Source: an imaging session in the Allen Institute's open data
# An image code in deep visual cortex that outlasts the mouse's interest, then is abruptly reshaped

For 52 minutes, a patch of excitatory neurons deep in one mouse's primary visual cortex reported eight familiar photographs with great constancy. The mouse gave up working for water halfway through, and the cells carried on as before. Then she stopped running, and their responses fell by more than half. During that rest her eye abruptly narrowed. When she ran again, at her old speed and with her old pupil size, the old pattern returned only in part. Most of the formerly reliable cells stayed weak, and several that had been almost silent for nearly an hour began to follow the flashes.

The patch also held a second, smaller population that worked in counterphase to the first. These cells were silenced by the pictures and became active in the grey gaps between them, at a level that depended on which picture had just gone.

## The circuit and the experiment

The cells lay 375 µm below the surface, probably in upper layer 5 or near its border with layer 4. Excitatory neurons at this depth combine input from the thalamus, the upper layers and other cortical areas, and layer 5 supplies much of the cortex's output. Here they expressed the calcium indicator GCaMP6f and were imaged 31 times a second. There were 68 cells after four likely duplicates were set aside. Some of the smaller ones may be dendrites, and cells that never fired would have been missed.

The mouse, a 133-day-old female, was head-fixed on a running disc. For an hour a photograph flashed for 250 ms every 750 ms, repeating until it changed to another of the eight. Licking after a change earned water. About 4% of flashes were omitted. She had seen these pictures in 21 earlier sessions and omissions in three. Five minutes of grey screen came before and after the task, and a short repeated film ended the session.

Response sizes below are changes in fluorescence, after removal of the glow from the surrounding mesh of axons and dendrites, the neuropil. "Activity" means detected calcium events, which miss many single spikes and can exaggerate differences in firing. Unless stated otherwise, numbers describe the first 52 minutes of the task.

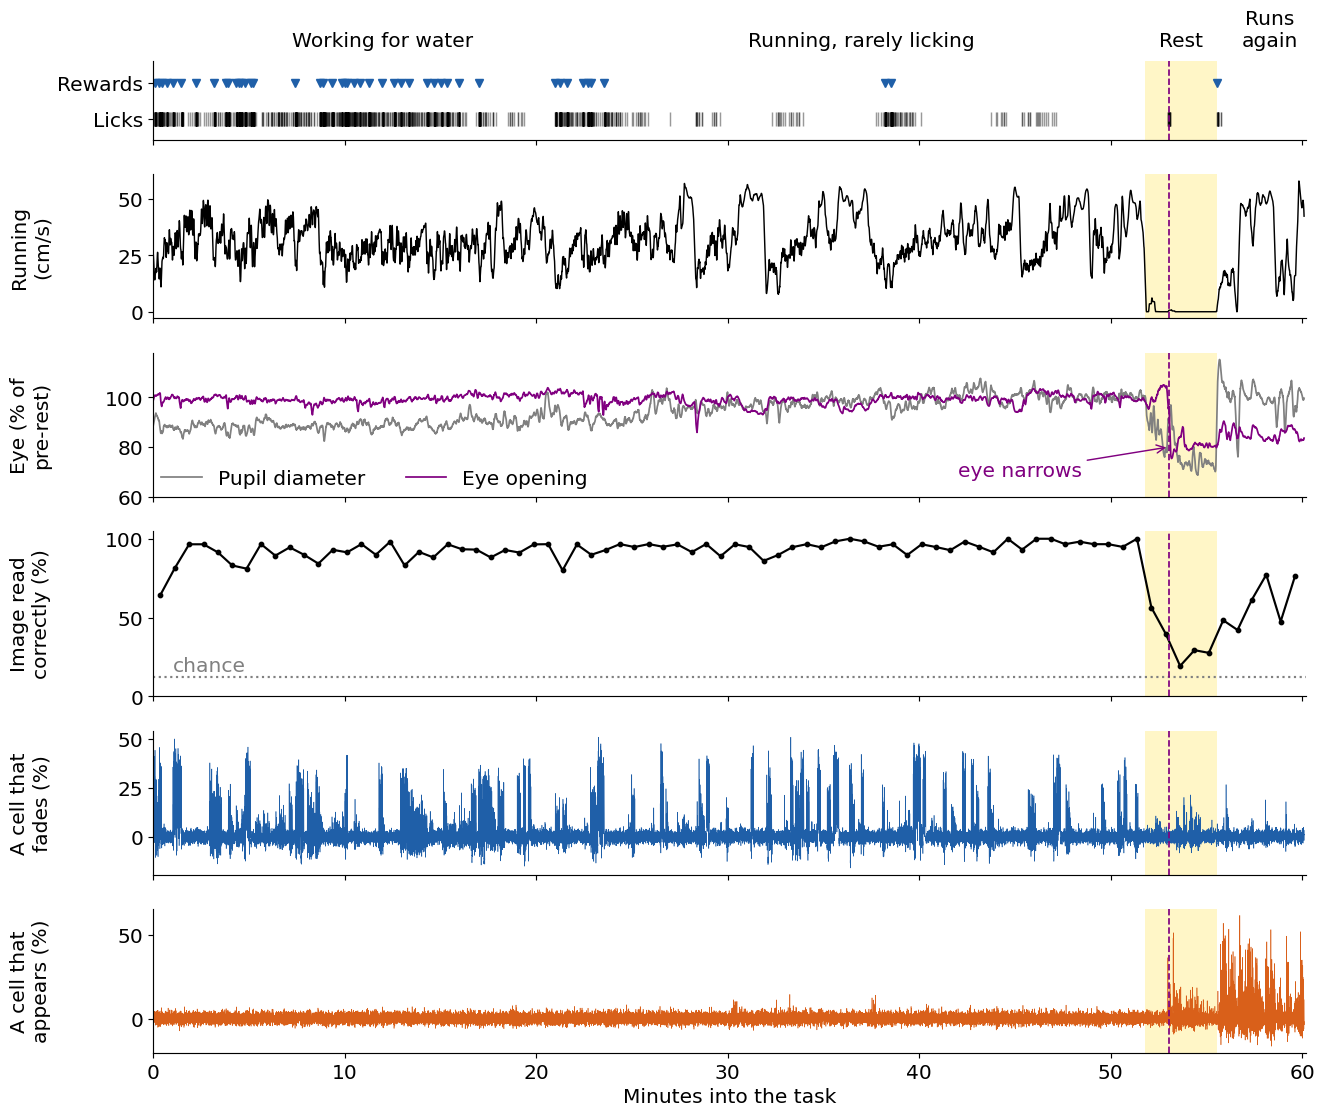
The hour fell into four parts. For 25 minutes the mouse worked, though not well, catching 38 of 91 changes. For the next 27 minutes she ran on but caught only 2 of 147. She then rested for almost four minutes, and ran again for the last four and a half. The fourth row of the figure shows how often the picture could be identified from the cells' response to a single flash. The bottom rows show the fluorescence of two cells whose fortunes crossed.

## 1. A sparse code persists when the mouse stops working

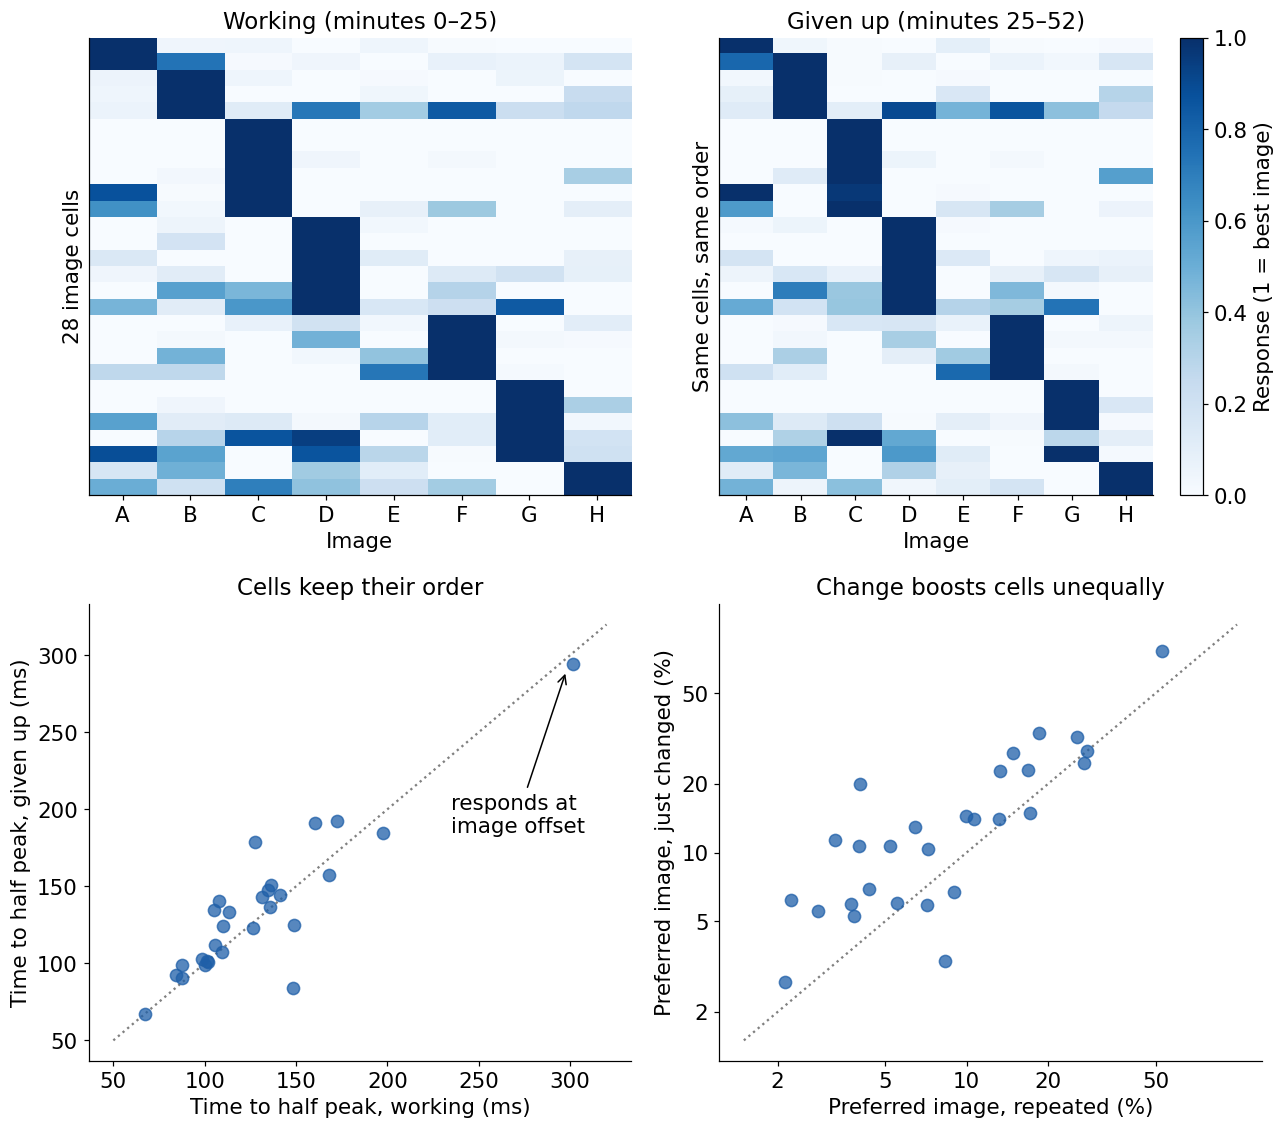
Twenty-eight of the 68 cells (41%) were clear image cells, meaning that they distinguished the pictures reliably and brightened by at least 2.5% for their best one. They were narrowly tuned. Eighteen gave more than half their maximum response to just one picture, and seven more to only two. Coverage was uneven: two pictures were the favourites of nearly half these cells, and one picture was nobody's favourite. Even so, the population's response to one flash identified the picture 93% of the time on held-out trials, against 12.5% by chance.

Giving up the task left this code intact, as the upper panels show. Twenty-five of the 28 cells kept the same best picture, and the median correlation between a cell's early and late tuning was 0.99. Responses were a median 9% larger in the later period, when the pupil was also about 10% wider. Identification rose from 90% to 95%, probably because the mouse stopped less often to lick.

Nor did the mouse's misses reflect weak responses. While she was working, changes she missed evoked slightly larger responses than changes she caught (1.13 against 0.91 times the average, a borderline difference, with slower running on the catches). Even after giving up, she slowed by 8.5 cm/s following a change, compared with about 2 cm/s or less following a repeat. The change still reached her legs. What had lapsed was probably the motivation to lick, somewhere downstream of these cells.

Apart from the image cells and the six gap cells described below, most of the remaining 34 cells did little during the task, with a median of less than one event a minute. Twenty of them responded repeatably to the film. The film came after the eye had narrowed, when some quiet cells had already woken, but about half of those it drove had stayed quiet to the pictures even then. Part of the silence therefore seems to reflect how little of the visual world eight pictures sample.

## 2. Stopping weakens the code

This mouse was moving during 89% of flashes, so the code just described belongs to a running animal. During her brief stops, image cells gave a median of about 0.6 of their usual response. Identification fell to 63%, from 97% at speeds above 20 cm/s. It was equally poor in the few stops with no licking nearby (64%). Braking also shifted the brain under the microscope, which may exaggerate the loss: in the steadiest stops, responses were about 0.7 of usual and identification 75–80%. Beyond about 20 cm/s, extra speed added nothing.

The long rest deepened the effect, although the brain was then steady. In its first 70 seconds, with the eye still wide open and the pupil shrinking, the 22 image cells that could be tested fell to a median 0.41 of their usual response. Identification dropped to 45%.

Locomotion is known to raise visual responses in mouse cortex, and its effects are already present in the thalamus (Nature Communications 2018, PMC6242985). One proposed cortical route runs through VIP interneurons, which are active during running and inhibit the somatostatin interneurons that restrain excitatory cells. Neither route was observed here. What the session does show is that moving, or the arousal that comes with it, mattered far more to these cells than working for reward.

## 3. After the eye narrowed, most image cells faded and other cells woke

At minute 53, partway through the rest, the lick sensor registered a six-second burst and the eye tracker briefly lost the eye. This looks like a bout of face grooming. Afterwards the measured area of the eye opening was 15–20% smaller, and it never recovered.

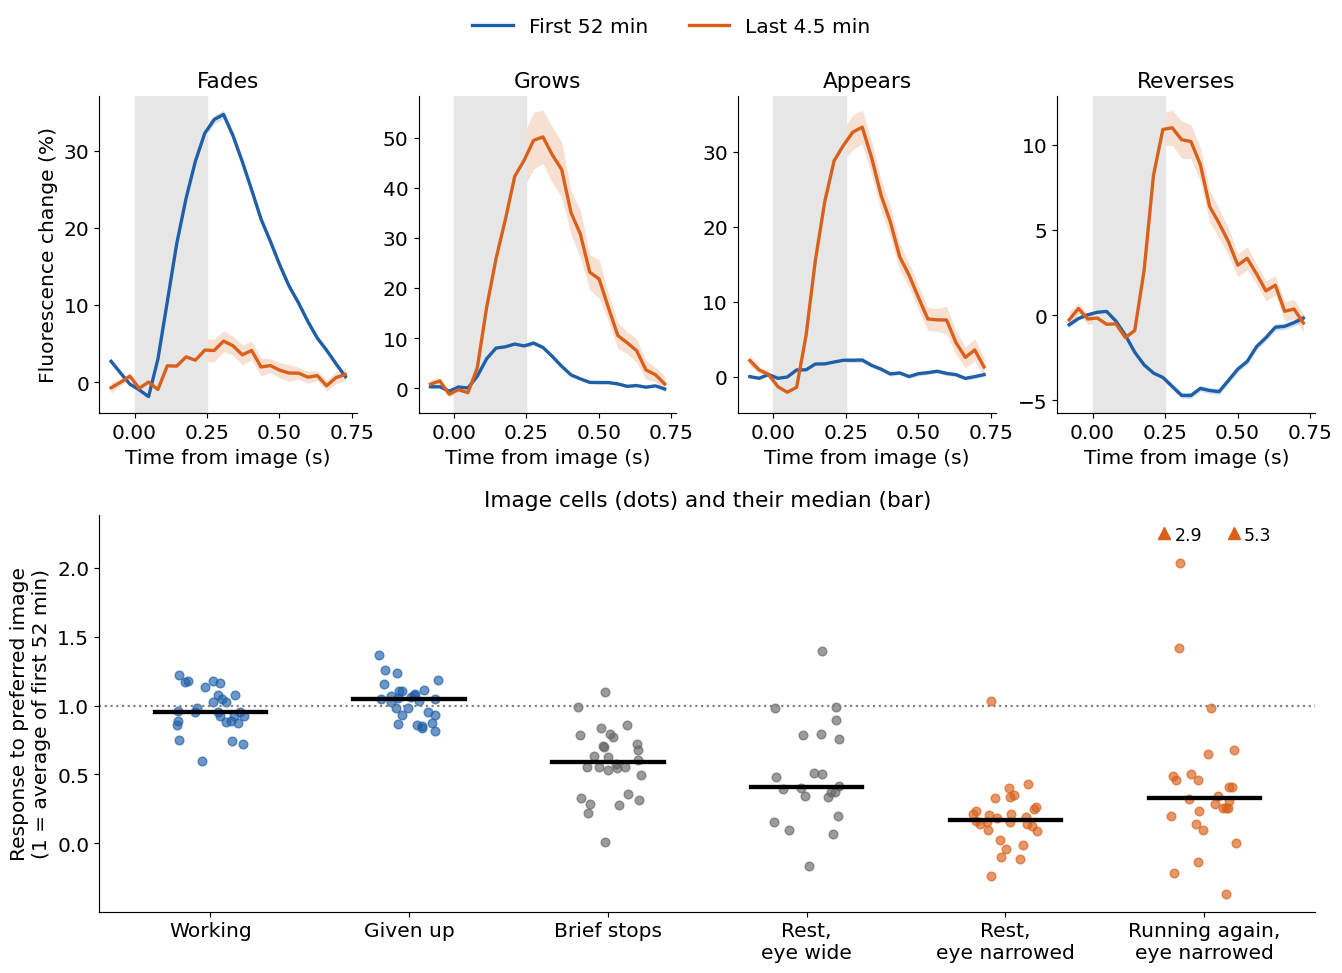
For the remainder of the rest, image cells gave only 0.17 of their usual response. When the mouse ran again they recovered to just 0.33, and 20 of the 28 remained below half strength. In eleven earlier stretches of the same length, the median had never fallen below 0.81. Most weakened cells (14 of those 20) still preferred the same picture.

Other cells moved the opposite way. Three image cells grew twofold to fivefold. Seven cells outside that group became more than three times as active as in any earlier stretch, something no cell had done before. The four clearest newcomers went from under one event a minute to between 8 and 41. They were tied to the flashes, though two fired almost entirely after each picture had gone, and all fell silent when the flashes ended. One small gap cell, which pictures had previously suppressed, was now excited by them. The upper panels show selected examples, with the picture's duration shaded. Summed over all cells, activity did not fall. It was about 30% higher than before, with nearly half the rise coming from one bursting cell.

The new pattern was a poorer code. Its correlation with the earlier pattern of responses across cells and pictures was 0.53, where earlier stretches had scored 0.89 to 0.98. A readout based on the old pattern identified 59% of flashes. A readout fitted to the new pattern reached only 64%, compared with 89–94% for equally short earlier stretches. The newcomers had not taken over: the four alone gave 41%, while the original image cells alone still gave 60%.

Running and pupil size explain only part of the loss. During fast running without blinks, with pupil diameter matched to within 1%, identification was 76% after the event and 99% before it, and responses were still only 0.41 of normal. The eye had shifted slightly in the vertical, but earlier running with the same gaze gave 94%. A slip of the focal plane is unlikely, because the pattern of resting brightness across cells was almost identical before and after (correlation 0.999).

My best guess is that the picture on the retina changed. A lowered lid, or fluid smeared over the cornea, could have masked or blurred it. Cells needing fine detail would lose their drive, and the inhibition they recruit would ease, releasing cells that prefer coarser features. The strongest newcomer fits this timing: it produced no events in the wide-eyed part of the rest and 12 a minute once the eye had narrowed, while the mouse was still stationary. The other three stayed nearly silent until she ran.

A lasting change of brain state, such as irritation or stress, remains possible. The readout also did badly in the first 20 seconds of the task (33%), with the eye wide open, although none of the four newcomers fired then. Other work shows that behavioural variation contributes to apparent drift in visual codes (eLife 2022, PMC9481246). If my guess is right, the condition of the eye contributes too, and can switch cells on as well as off.

## 4. Six cells fill the gaps between pictures

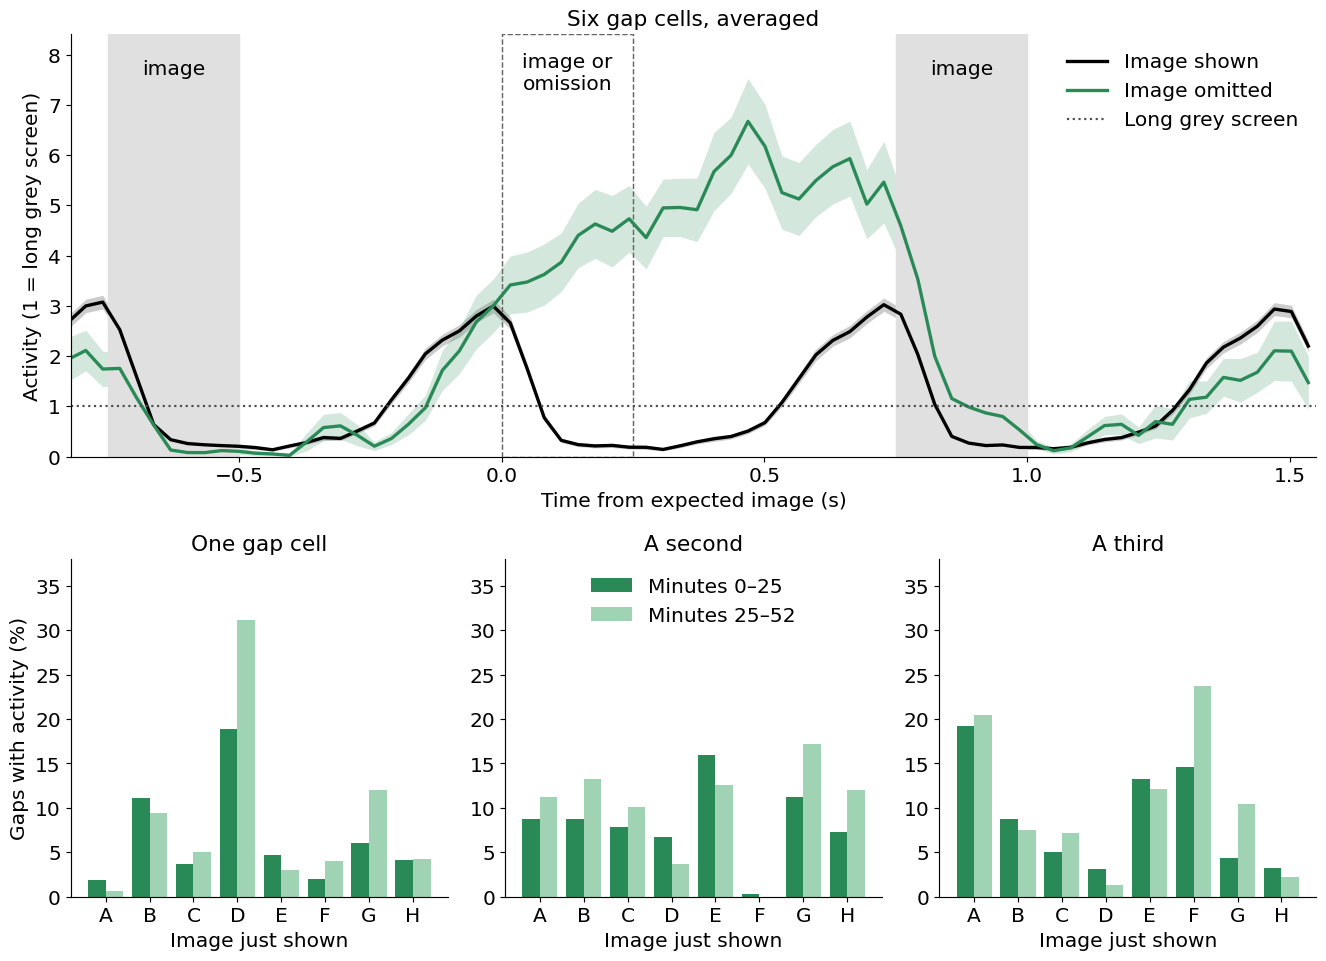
Six cells (9%) clearly brightened during the ordinary grey gaps and did more still when a picture was omitted; a few others showed weaker versions of the pattern. The six were scattered across the field and none was an image cell. Though few, they supplied 23% of all detected activity.

Each picture shut them down within about 100 ms, on average to a fifth of their level on a long grey screen. They stayed low until roughly 250 ms after the picture ended, then climbed, averaging 2.6 times the grey-screen level just before the next flash. When that flash was omitted, they kept climbing and averaged 5.1 times the grey-screen level (2 to 16 times in individual cells) until a picture finally arrived. They were therefore doing more than returning to rest.

This could be mistaken for a signal that an expected picture is missing. The timing mostly argues otherwise. The rise began before the mouse could know that a flash would be omitted, and in five of the six cells it did not steepen when the flash failed to appear. The sixth, which responded most strongly to omissions, is an exception: its fluorescence rose three times faster after the expected onset than before. That could be a true omission response, or simply a later ramp.

Omissions barely altered running or pupil size, and the response was as large with no licking nearby. It persisted after the mouse gave up the task. It did depend on her state, falling to about a ninth of its usual size over the 14 omissions during the rest. Activity in ordinary gaps had already dropped to about a fifth before the eye narrowed.

In the upper layers, such ramps are typical of VIP interneurons and rare in excitatory cells (eLife 2020, PMC7043888). Electrical recordings in this task found that firing ramps through omissions without interruption, and that picture-suppressed cells are more common in deeper layers (Science Advances 2025, PMC12094227). The gap cells fit that description. A plausible mechanism is a steady excitatory drive, present during running, which each picture interrupts with inhibition. The overshoot would then be a rebound as the inhibition decays. Because the rhythm never varied, this session cannot separate rebound from learned anticipation.

## 5. The gap retains a trace of the picture

The gap cells were not a uniform clock. In five of the six, activity in the last quarter-second of the gap depended on which picture had just been shown, although the screen was by then the same grey. The lower panels above show three of them. One was active in 26% of gaps after one picture and 1% after another. A second was active in about 11% of gaps after seven of the pictures, but in only 1 of 524 gaps after the eighth. That same eighth picture was among the best for a third cell.

These preferences were stable in four cells, with correlations of 0.83 to 0.95 between the working and non-working periods. In the three cells shown, they also held during running without licks. From the six cells alone, the preceding picture could be identified in 23% of gaps, about twice chance.

One shared wave of inhibition would make all gap cells favour the same pictures, and they did not. Each may receive its own picture-specific mixture of inhibition and delayed excitation, or simply inherit an afterimage from the retina. Either way, the result is a weak record of the last picture that is present just as the next arrives, when a comparison would be useful. Nothing here shows that the mouse used it.

## 6. Image cells keep their own timing and their own sensitivity to change

Image cells reached half their peak a median 119 ms after picture onset. Twenty-seven fell between 67 and 187 ms, and one responded at 298 ms, just after the picture vanished. These times include the indicator's own rise. The order was repeatable (rank correlation 0.80 between the working and non-working periods; second figure, lower left), and a typical cell shifted by only 11 ms. Four cells that shared a favourite picture responded at 67, 99, 108 and 142 ms, so the picture alone did not set the delay. Differing amounts of direct thalamic and recurrent cortical input could produce such a spread, though the order does not show that one cell drives the next.

A newly changed picture evoked a median 1.44 times the response to the same picture after several repeats (second figure, lower right). Cells ranged from 0.4 to 5 times, and each tended to keep its own ratio (rank correlation 0.76). Twelve were significantly boosted and one significantly reduced. Two of the four strongest cells were not boosted at all. The neuropil's response doubled, so these cells' favourite responses adapted less than the tissue around them. During running without licks the median boost was smaller, about 1.2.

Depressing synapses, which weaken with repetition, are a likely cause, and models built on them can perform this task (PLoS Computational Biology 2021, PMC8480767). Consistent with recovery during a pause, responses were 15% larger after an omission.

Two other apparent effects of change were probably caused by the mouse's braking. Image cells dipped to about 0.8 of their steady response on the second flash of a new picture, and gap cells halved their activity after a change. The first effect vanished, and the second nearly did, when only running trials without licks were compared.

## 7. Stops and gaze shape how cells fluctuate together

Flash-to-flash variation was mostly private to each cell. Image cells with different favourites had a mean correlation of 0.01. The 52 well-separated pairs with the same favourite averaged 0.06 while that picture was on, and 0.01 during other pictures. Much of that excess arose when the mouse slowed or stopped. Above 10 cm/s the average was only 0.02, within the range of chance, yet individual pairs ran from −0.4 to +0.4.

Gaze explained much of this spread. In 19 of the 28 image cells the response depended on horizontal eye position, and in nine it differed more than twofold between leftward and rightward gaze. Cells that favoured the same direction rose and fell together, while cells that favoured opposite directions alternated. Their gaze preferences tracked the pairs' correlations closely (0.83). A small eye movement probably slides a feature of the picture into one cell's receptive field and out of another's.

With gaze accounted for, a weak coupling of 0.04 remained during running, more than in any of 1,000 random regroupings. Similarly tuned neurons are known to connect preferentially, within and across layers (Nature 2025, PMC11981947). Such wiring, or shared input, could explain this remainder. An individual strong pair might also be a cell body and a distant piece of its own dendrite.

The gap cells formed only a loose group. Each was active on 13–44% of omissions. They were active together somewhat more often than chance, as their common dependence on running would predict, but their response sizes were almost uncorrelated (0.02). Their smooth ramp is thus an average over cells that take part intermittently.

## What this session adds

In this patch of deep cortex, one set of cells described the picture on the screen while another was most active in its absence and kept a faint record of it. Neither needed the mouse to be working, and both weakened when she stood still. The code's stability over 52 minutes, and its abrupt change afterwards, suggest that it held steady only as long as the animal's state and view did. That last inference rests on one unplanned event in one mouse. Deliberately blurring or masking the eye during steady running would test it.

